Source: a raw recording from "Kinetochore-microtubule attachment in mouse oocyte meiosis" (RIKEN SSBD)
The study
The authors ask how the stability of kinetochore-microtubule attachments is regulated in space and time during meiosis I, looking at Aurora B/C kinase, the phosphatase PP2A-B56 and the stretching of bivalents (paired homologous chromosomes).

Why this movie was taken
It is one of many recordings in a set of oocytes expressing mNeonGreen-Nsl1 (Nsl1 is a kinetochore protein), PP2A-B56ε-mNeonGreen, or the fusion PP2A-B56ε-mNeonGreen-Nsl1, presumably to compare the phosphatase fused to Nsl1 with controls. The file name lists mNeonGreen-Nsl1 and B56ε-mNeonGreen-Nsl1; which one this oocyte had is not recorded. Left panel: confocal fluorescence, maximum projection of 17 planes 1.5 µm apart, green the fusion, magenta H2B-mCherry (chromosomes). Right panel: transmitted light, middle plane only. The field is 30 µm, so not the whole oocyte. 59 frames, about 15.1 min apart, 0 to 876.2 min; the stage at the first frame is not recorded and no treatment time is given. Fast events fall between frames and depth is lost in the projection. Whole-field jumps are probably microscope re-centring. Images are smoothed, gamma 0.8, with one fixed contrast per channel; bleaching is uncorrected, and a weak channel can show mostly background.

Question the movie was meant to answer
Where is the green fusion over time, and how do the chromosomes behave during meiosis in an oocyte expressing it?

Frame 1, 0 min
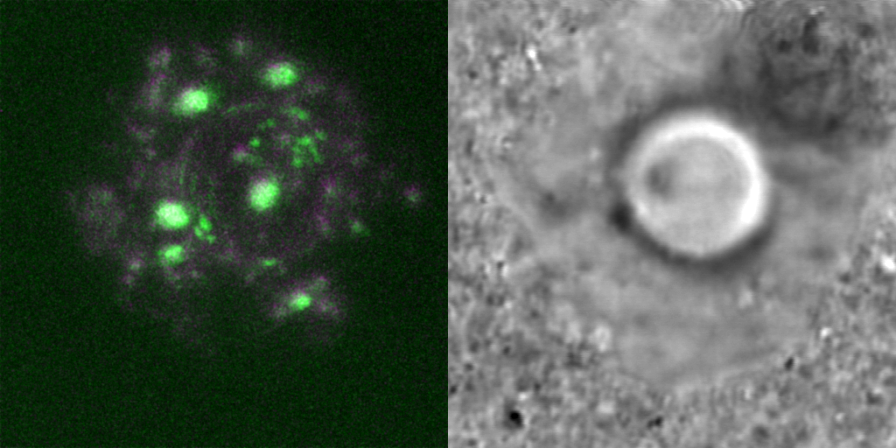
This is a fully grown mouse oocyte still in prophase I arrest, with its nucleus (the germinal vesicle) intact. Transmitted light shows a smooth nucleoplasm free of granules, set in granular cytoplasm, with one large round nucleolus about 10 µm across. Chromatin is uncondensed: H2B-mCherry gives only faint patches and a weak rim around the nucleolus, with no separate bivalents.

When arrest ends, the nuclear envelope normally breaks down, bivalents condense, and a spindle assembles without centrosomes. Kinetochores, of which Nsl1 is an outer component, then capture microtubules. Aurora B/C destabilises attachments, which helps correct errors, while PP2A-B56 opposes it. If this oocyte carries B56ε fused to Nsl1, the phosphatase should sit at kinetochores and might stabilise attachments early; if it carries Nsl1 alone, it is a control.

The fusion is already nuclear, in two forms. Small granules cluster beside the nucleolus, probably centromeres gathered at perinucleolar heterochromatin. Several bodies about 2 µm wide, some overlapping H2B, lie elsewhere in the nucleus; these could be chromocentres or nuclear bodies holding excess expressed protein. Bodies that large are not single kinetochores, so kinetochore loading can be judged only once the chromosomes condense.

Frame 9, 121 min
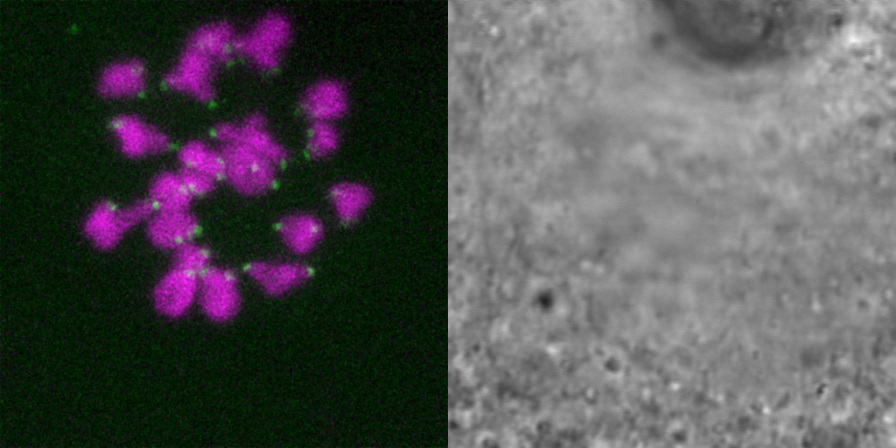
The oocyte has resumed meiosis. Chromatin condensed first: by 45 min H2B-mCherry already marked thick threads while the nucleolus and nuclear border persisted. Both were gone at 60 min, so envelope breakdown fell within that interval, as expected when CDK1 activity rises. The threads then shortened into compact, mostly separate bivalents by 106 min, and their brighter H2B probably reflects compaction, perhaps with continued H2B-mCherry expression.

The fusion's large bodies shrank during condensation and gave way to small dots, often paired, at chromosome edges and tips, fitting kinetochores. At 45 min these bodies sat on condensing chromosomes, which favours chromocentres, although excess protein may also have dispersed.

Many outer bivalents now point their dots inward, and at least one is drawn out with dots at opposite ends. This suggests early microtubule pulling, but microtubules are unlabelled, and no plate has formed. Either construct would mark kinetochores, so its identity remains open.

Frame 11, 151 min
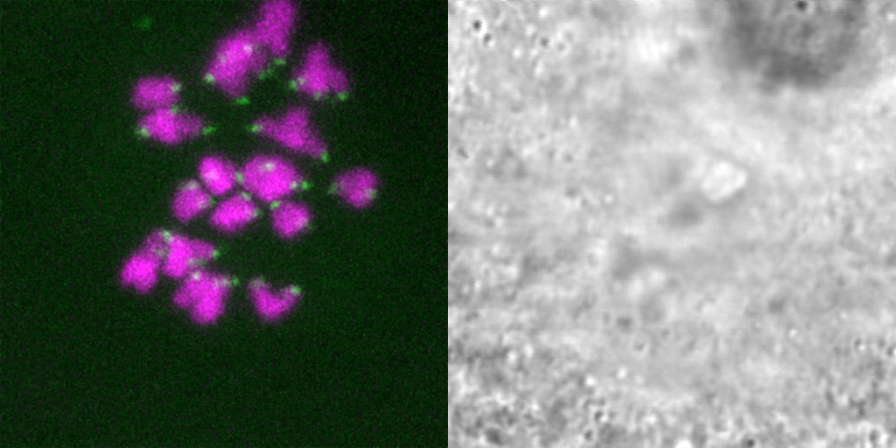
The oocyte is in prometaphase I, roughly 1.5 h after envelope breakdown, and its bivalents are being sorted and pulled but not aligned. The merged central chromatin resolved by 136 min into distinct rounded bodies, with stretched bivalents mostly around them.

Several bivalents now have kinetochore dots at separate drawn-out tips, with the chromosome body bulging between them, as expected if the two homologues' kinetochores are pulled apart while chiasmata hold them together. One outer bivalent keeps its dots about 4 µm apart in all three frames, so its stretch lasts, and its inner dot protrudes slightly beyond the H2B. Another, probably the same chromosome throughout, changes from elongated to V-shaped with its dots closer, suggesting reorientation or lost tension, although projection could contribute.

This mixture suggests uneven, partly changing microtubule engagement. In other mouse oocytes, early stretching can involve lateral contacts, so it does not prove stable end-on attachment or premature stabilisation by B56.

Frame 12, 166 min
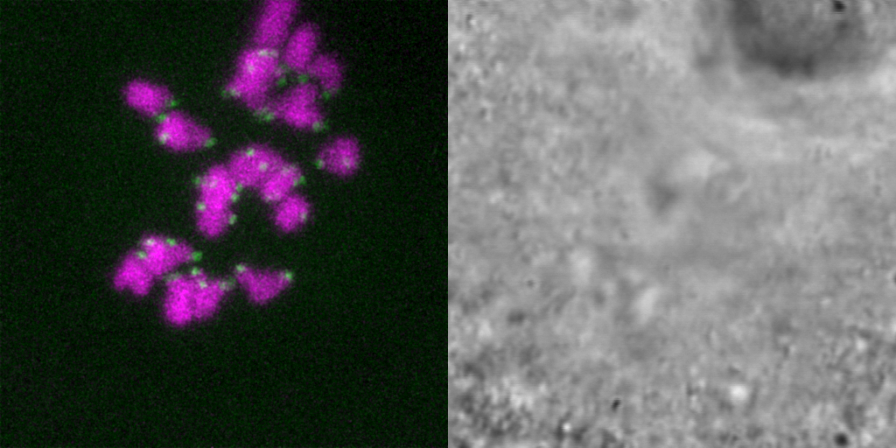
The bivalents remain in prometaphase, still being rearranged and spread over much of the field with no plate. The central group has opened from a compact cluster of rounded bodies into an arc. In its left limb, probably two neighbouring bivalents, kinetochore dots now lie on opposite sides of the chromatin, about 2–3 µm apart. This is what early bi-orientation would look like, though side-on microtubule contacts or overlap in projection could also explain it.

Elsewhere tension seems to shift rather than build steadily. The outer bivalent whose stretch had persisted now has its dots about 3 µm apart instead of 4, and the one nearer the upper group, if correctly followed, shortened from about 5 to 3.5 µm. A lower bivalent instead widened from about 2.5 to 3 µm. Tilting could contribute, but attachments are probably still being remodelled, which argues against uniformly locked attachments at this stage. The fusion remains at kinetochores, with no visible redistribution.

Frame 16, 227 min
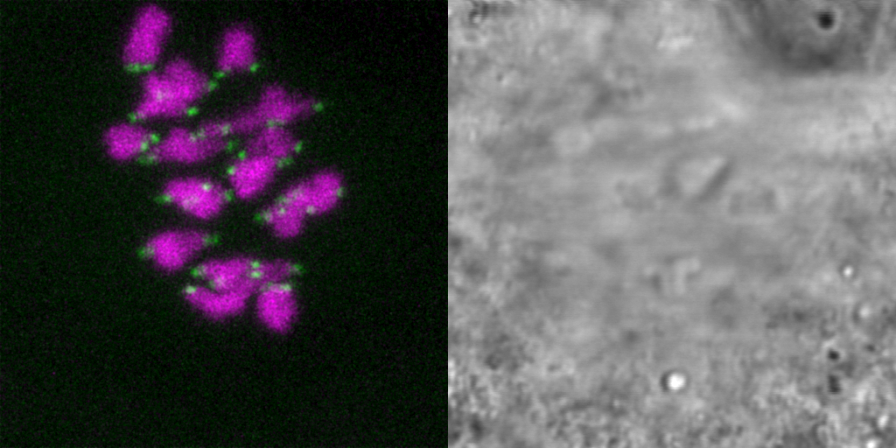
The oocyte is moving from scattered pulling toward organised bi-orientation, at about 2.5–3 h after envelope breakdown. From 196 min, more central bivalents carry kinetochore dots at opposite ends, and by 227 min most of these ends share roughly one axis. Transmitted light now shows faint streaks along that axis in the granule-free zone, probably a bipolarising spindle, which would give homologous kinetochores two opposing pulls. One upper bivalent appears drawn into a thin strand with dots about 6 µm apart, although overlapping chromosomes could exaggerate this.

Alignment lags behind: bivalents still form a broad band, not a tight plate. Several outer bivalents keep both dots on their inward face, as if held at the spindle surface. The lower bivalent previously stretched to 3 µm had, if correctly followed, dots only about 1.3 µm apart by 181 min and remained compact, so early stretch was reversible. The fusion stays at kinetochores, and its identity is unresolved.

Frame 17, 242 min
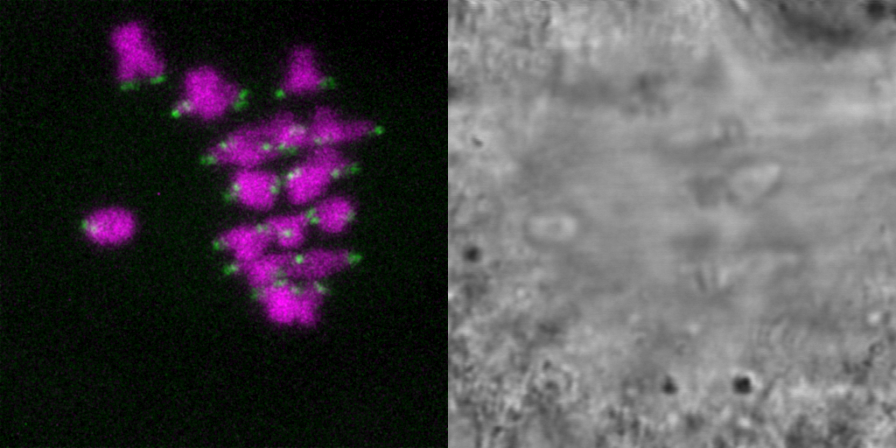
The bivalents are congressing, and the spindle now holds most of them along one shared axis. The main group has narrowed from about 16 to 11 µm along that axis, with many kinetochore pairs at opposite ends and the transmitted-light streaks still running parallel. It remains a loose band. The upper outer bivalents are also engaging: their dots still face inward but have spread (roughly 2.5 to 3.3 µm in one), as if the two homologues were being drawn toward opposite poles along the spindle surface.

One bivalent is the exception. Its centre lies about 12 µm from the band's centre, roughly 5 µm beyond the band's edge and near the edge of the granule-free zone, with its visible dots facing away from its fellows. This fits mono-orientation, both homologues drawn toward one pole. It may be the bivalent whose dots previously faced inward on that side, which would mean it travelled and turned within 15 min, but tracking is uncertain. Such chromosomes also occur in normal prometaphase, so they do not identify the fusion, which stays at kinetochores.

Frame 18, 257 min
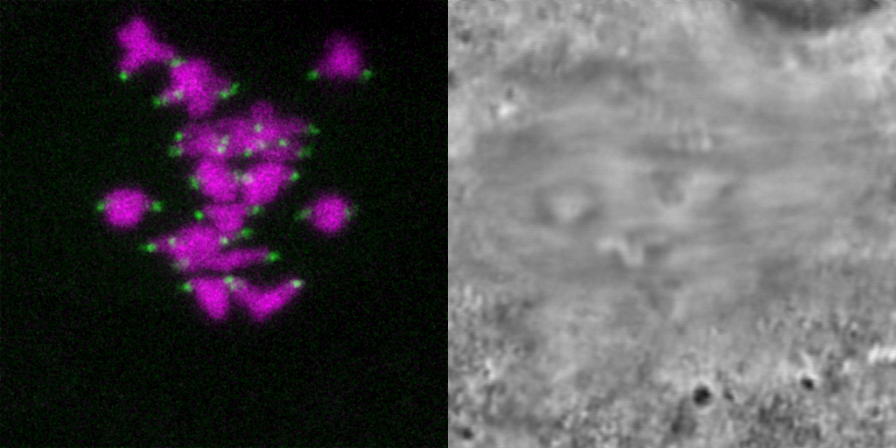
The stray bivalent is being brought into the biorientation pattern. If it is the same chromosome, its previously unopposed homologue has now engaged the other pole: kinetochore dots sit at both ends, about 3.7 µm apart along the spindle axis, and its distance from the main group has fallen from about 12 to 7 µm. The apparent mono-orientation was therefore transient, although a hidden second dot at 242 min cannot be excluded. Either fresh capture or correction of a faulty attachment would explain this; both argue against this kinetochore pair being locked in an early wrong state.

Congression is not uniformly inward. A bivalent previously at the opposite edge of the band now stands apart from it, yet keeps dots at both ends, so chromosomes probably still slide along the spindle while bi-oriented. The upper outer bivalents have their dots further apart (about 2.1 to 3.6 µm in one), consistent with increasing tension. Parallel transmitted-light streaks, now clearer, suggest a better-ordered spindle. No tight plate exists, and the fusion remains at kinetochores.

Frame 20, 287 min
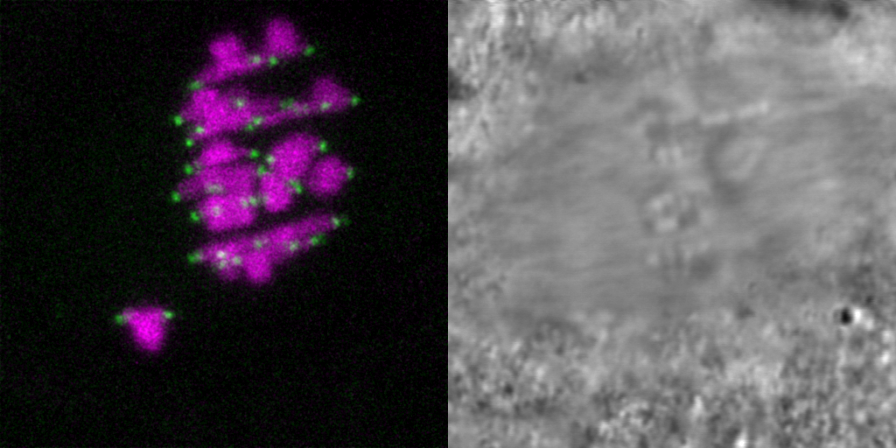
The oocyte is in late prometaphase, about 4 h after envelope breakdown, and congression is gathering nearly all bivalents into one tighter band. Both strays flanking the band had closed in by 287 min, one apparently merging with it by 272 min and the other now at its edge. The two upper outer bivalents, about 14 µm apart along the spindle axis at 257 min, are now less than 4 µm apart, as if both had slid along the spindle surface toward its middle.

One lower bivalent, if correctly followed, did the reverse: it lay about 3 µm poleward of the band's centre at 272 min and is now about 8 µm away, at the edge of the granule-free zone. Its kinetochore dots still face the spindle, 3–4 µm apart, suggesting that it remains engaged with both poles and that poleward excursions still occur.

Stretched bivalents and transmitted-light streaks tilt together slightly, so the spindle has probably rotated. The band remains about 12 µm deep along its axis, and the fusion stays at kinetochores.

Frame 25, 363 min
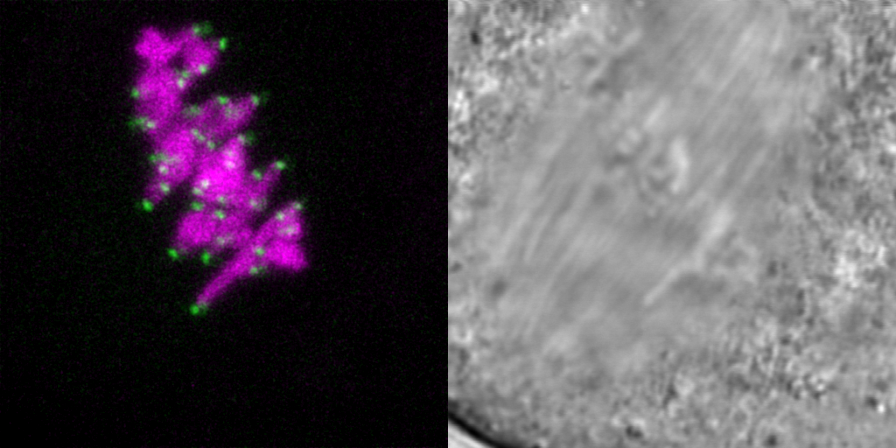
The bivalents are settling toward metaphase, about 5 h after envelope breakdown, while the spindle carrying them turns. Transmitted-light streaks and stretched bivalents tilt together by roughly 40°, so the whole spindle has rotated in view. The chromosome band remains oblique to the new axis.

The lower bivalent that had moved poleward slid back and reached the band's end by 317–332 min, keeping kinetochore dots on both sides. Another bivalent moved out toward the opposite pole at 302–317 min and was back in the band by 332 min. Bi-oriented bivalents therefore still move along the spindle, and the band has narrowed only from about 12 to 8–10 µm. One lower bivalent now has a thin chromatin arm ending in a kinetochore dot, suggesting strong pull, although overlap obscures its full length.

The oocyte margin has entered view near one end of the spindle, perhaps early migration, though rotation or re-centring could contribute. The fusion's diffuse cytoplasmic signal, declining since about 180 min, has faded to the display floor, while the kinetochore dots have become brighter. Loading onto kinetochores or turnover of the soluble pool would fit; bleaching alone would not brighten the dots. No homologues have separated.

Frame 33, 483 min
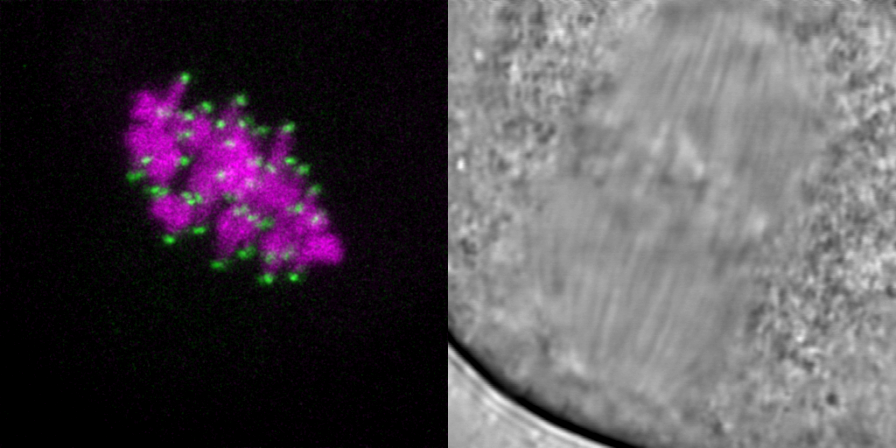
The oocyte has reached a near-metaphase configuration about 7 h after envelope breakdown, with bivalents side by side and most homologues apparently bi-oriented. The long chromatin arm shortened by 378 min and had drawn into the band's edge by 408 min. From 423 min most stretched bivalents lie parallel, and by 468 min kinetochore dots form a row along each face. Some dots on one face resolve into close pairs, consistent with sister kinetochores sharing a pole. The band is now about 7–8 µm deep, much of it probably the length of the stretched bivalents themselves.

The spindle still moves as a unit: after small swings either way, its streaks turn about 15° further between 468 and 483 min, in the same direction as the earlier rotation. Its chromosomes also approach the nearest oocyte margin by about 3 µm after 393 min, from roughly 21 to 18 µm, which supports the start of cortical migration, the step that prepares an asymmetric division, although rotation may contribute.

The fusion stays at kinetochores. Homologues remain joined, so either construct is compatible with alignment here, without anaphase onset.

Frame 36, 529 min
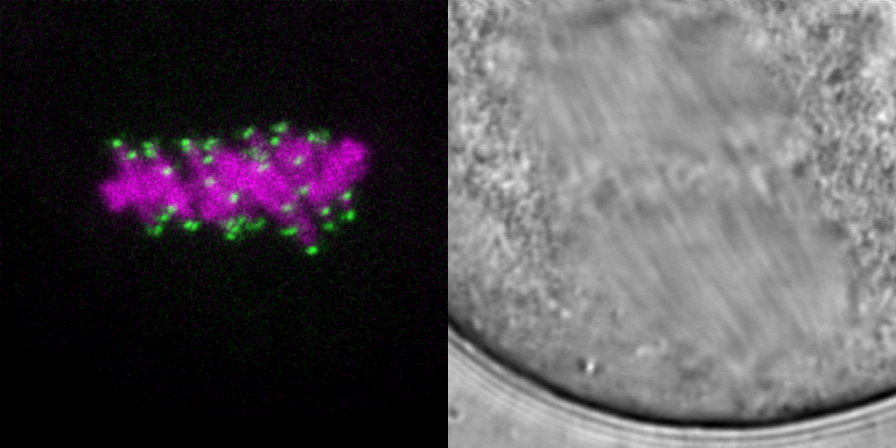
The oocyte is holding a near-metaphase I arrangement at about 7.5–8 h after envelope breakdown, with homologues still joined. By 499 min most stretched bivalents lie parallel to the spindle streaks, with kinetochore dots, many in close sister pairs, along both faces of the band. Some bivalents reach out as thin chromatin arms tipped by dots at 499–514 min. By 529 min those on one face have mostly drawn in, while one remains on the other, so bivalents probably still shift slightly while bi-oriented, though rotation could contribute. The band is now about 6–7 µm deep, but its bivalents are staggered.

The spindle streaks turn by about 55° and the chromosome band by only about 40°, so the band ends more oblique to the spindle than before. The nearest oocyte margin swings the same way by about 20°. Rolling of the whole oocyte can account for only part of this, and the spindle probably pivots within the cytoplasm. The chromosomes come about 2 µm closer to that margin, consistent with slow migration continuing.

The fusion stays at kinetochores, and its identity remains open.

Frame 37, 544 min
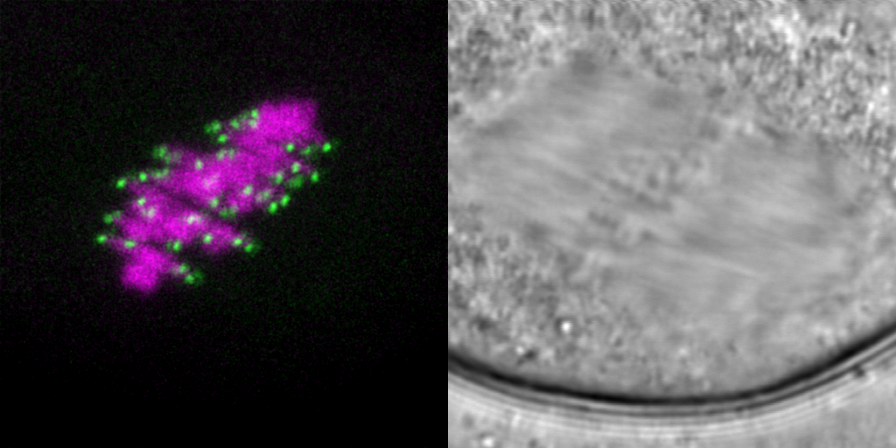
The oocyte remains near metaphase I about 8 h after envelope breakdown, with homologues still joined, while its whole spindle turns. Spindle streaks and stretched bivalents swing together by roughly 35–40°, whereas the nearest oocyte margin appears to swing only about 10–15°. In-plane rolling of the oocyte therefore does not explain all of this turn: the spindle probably also pivots within the cytoplasm, towards lying parallel to that cortex, although out-of-plane tilt could contribute. In other mouse oocytes, actin helps move and reposition the spindle; actin is not visible here. The chromosomes lie at most about 2 µm nearer the margin, weak evidence for migration.

The bivalents keep their arrangement through the turn. Kinetochore dots still line opposite faces, dark gaps separate neighbouring bivalents, and the band stays oblique to the streaks. This is what attachments to both poles should produce. The thin arm seen at 529 min no longer stands out, probably drawn in or hidden by the new view. The fusion stays at kinetochores.

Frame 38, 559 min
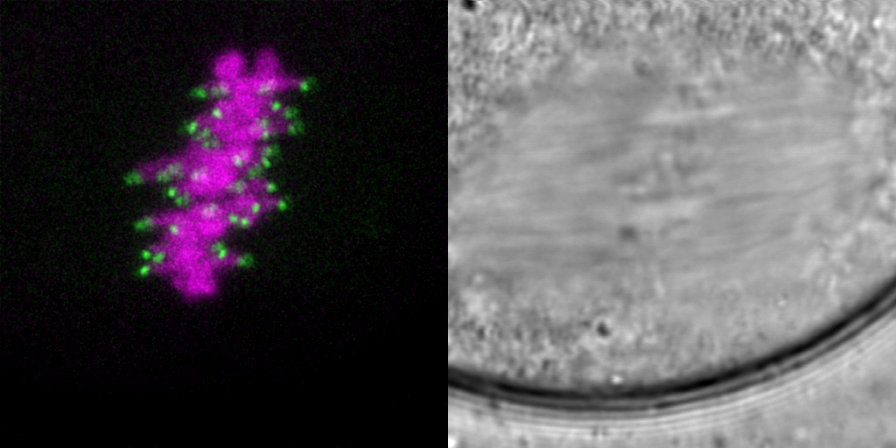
The bivalents stay near metaphase I, bi-oriented but staggered, about 8.4 h after envelope breakdown, with homologues still joined. Spindle streaks swing by roughly 25° and the chromosome band slightly more, about 30°, which recovers some of the obliqueness gained during the previous turns. The band still lies about 30° from perpendicular to the spindle, so the bivalents have not levelled into a true plate. Kinetochore dots, many in close pairs, still flank both faces.

Alignment is not rigid: one bivalent near the middle now extends a chromatin arm tipped by kinetochore dots some 3 µm beyond its neighbours on that face. This probably reflects strong poleward pull or a small excursion, and one arm alone does not signal anaphase.

The oocyte margin turns by only about 10–15° the same way, so the spindle probably still pivots within the cytoplasm. The chromosomes come no nearer to it, giving no further support for migration. The fusion stays at kinetochores.

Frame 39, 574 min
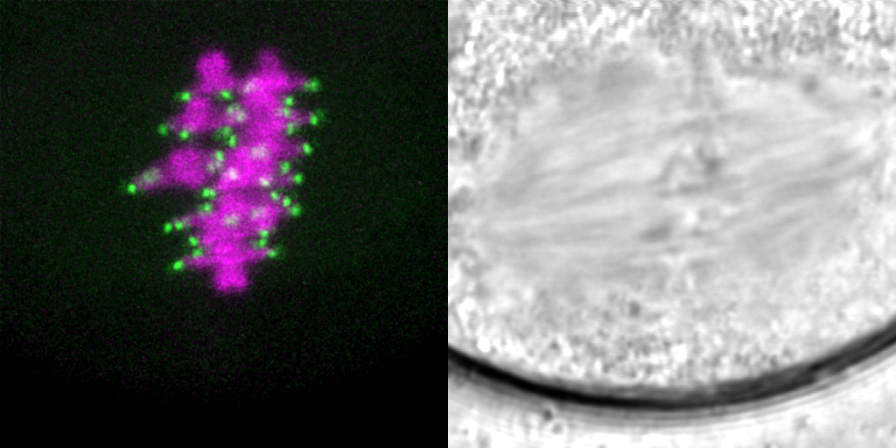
The bivalents have not tightened into a plate; they remain bi-oriented but staggered along the spindle. Toward one spindle end, two or three bivalents now stand partly apart from the main column, and kinetochore dots line the cleft between them. The bivalent with the protruding arm is clearest: its outer dot still reaches 2–3 µm beyond its neighbours, and other dots, probably its own, lie on the opposite side of its body, about 6 µm away. Dots on both sides suggest whole bivalents displaced while pulled from both poles, rather than homologues separating in anaphase. A sharper focus or rolled view could have revealed an existing stagger.

Streaks and chromosomes turn together by only about 5–10°, while the margin appears to tilt slightly the other way. The chromosomes come no nearer to it, so migration gains no support. The fusion stays at kinetochores.

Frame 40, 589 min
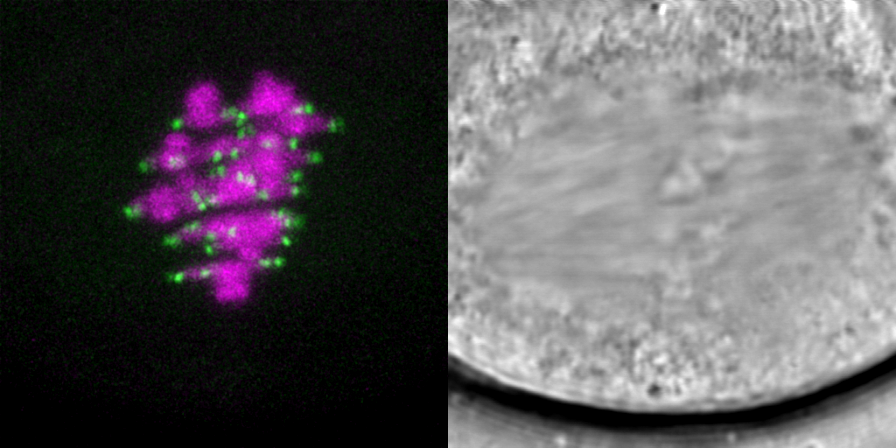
The bivalents are still held between both poles and staggered along the spindle about 8.8 h after envelope breakdown, which supports the reading of displaced whole bivalents over homologue separation. In the bivalent with the protruding arm, if correctly followed, chromatin now lies within about 2 µm of its outer kinetochore dot, and its opposite dots are nearer, roughly 4.5–5 µm instead of 6. The arm has recoiled as the chromosome body moved poleward, suggesting local loss of tension, though tilt could contribute.

A neighbouring bivalent has also shifted that way, while another reaches out toward the opposite pole, so part of the band is now deeper, about 13 µm. The lowest bivalent remains stretched across about 7 µm, its chromatin bulging sideways between the dots. Clearer clefts along the streaks may reflect better-resolved bivalents rather than movement.

The spindle has hardly turned and its chromosomes are no nearer the margin. The fusion stays at kinetochores; there is no anaphase.

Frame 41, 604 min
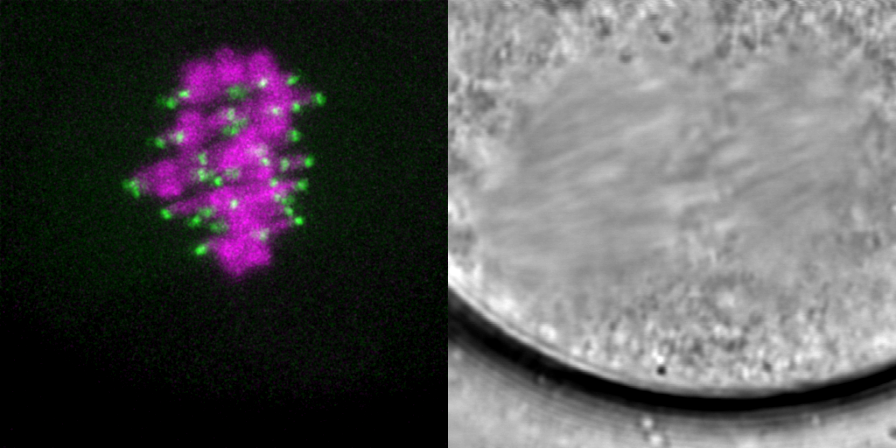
The oocyte still holds its homologues together about 9 h after envelope breakdown, with bivalents bi-oriented but not levelled into a plate. The bivalent that had shifted poleward has not returned: its outer kinetochore dots still reach about 2 µm beyond its neighbours, with its likely opposite dots about 5 µm away. Its displacement therefore lasts at least 15 min rather than being a brief oscillation. The gap between the two end chromatin masses nearest the margin's far side has closed into three adjoining lobes, either by sideways packing or through a changed view.

Streaks and stretched bivalents turn together by roughly 5–15°, while the nearest margin tilts the other way. One spindle end now points more toward the cortex, modest evidence that the spindle is pivoting within the oocyte. The chromosomes themselves are no closer to the margin, so pole-first migration is only a possibility. The fusion remains at kinetochores, and a faint diffuse signal is again detectable inside the oocyte but not outside it, as if a soluble pool were returning. There is no visible anaphase.

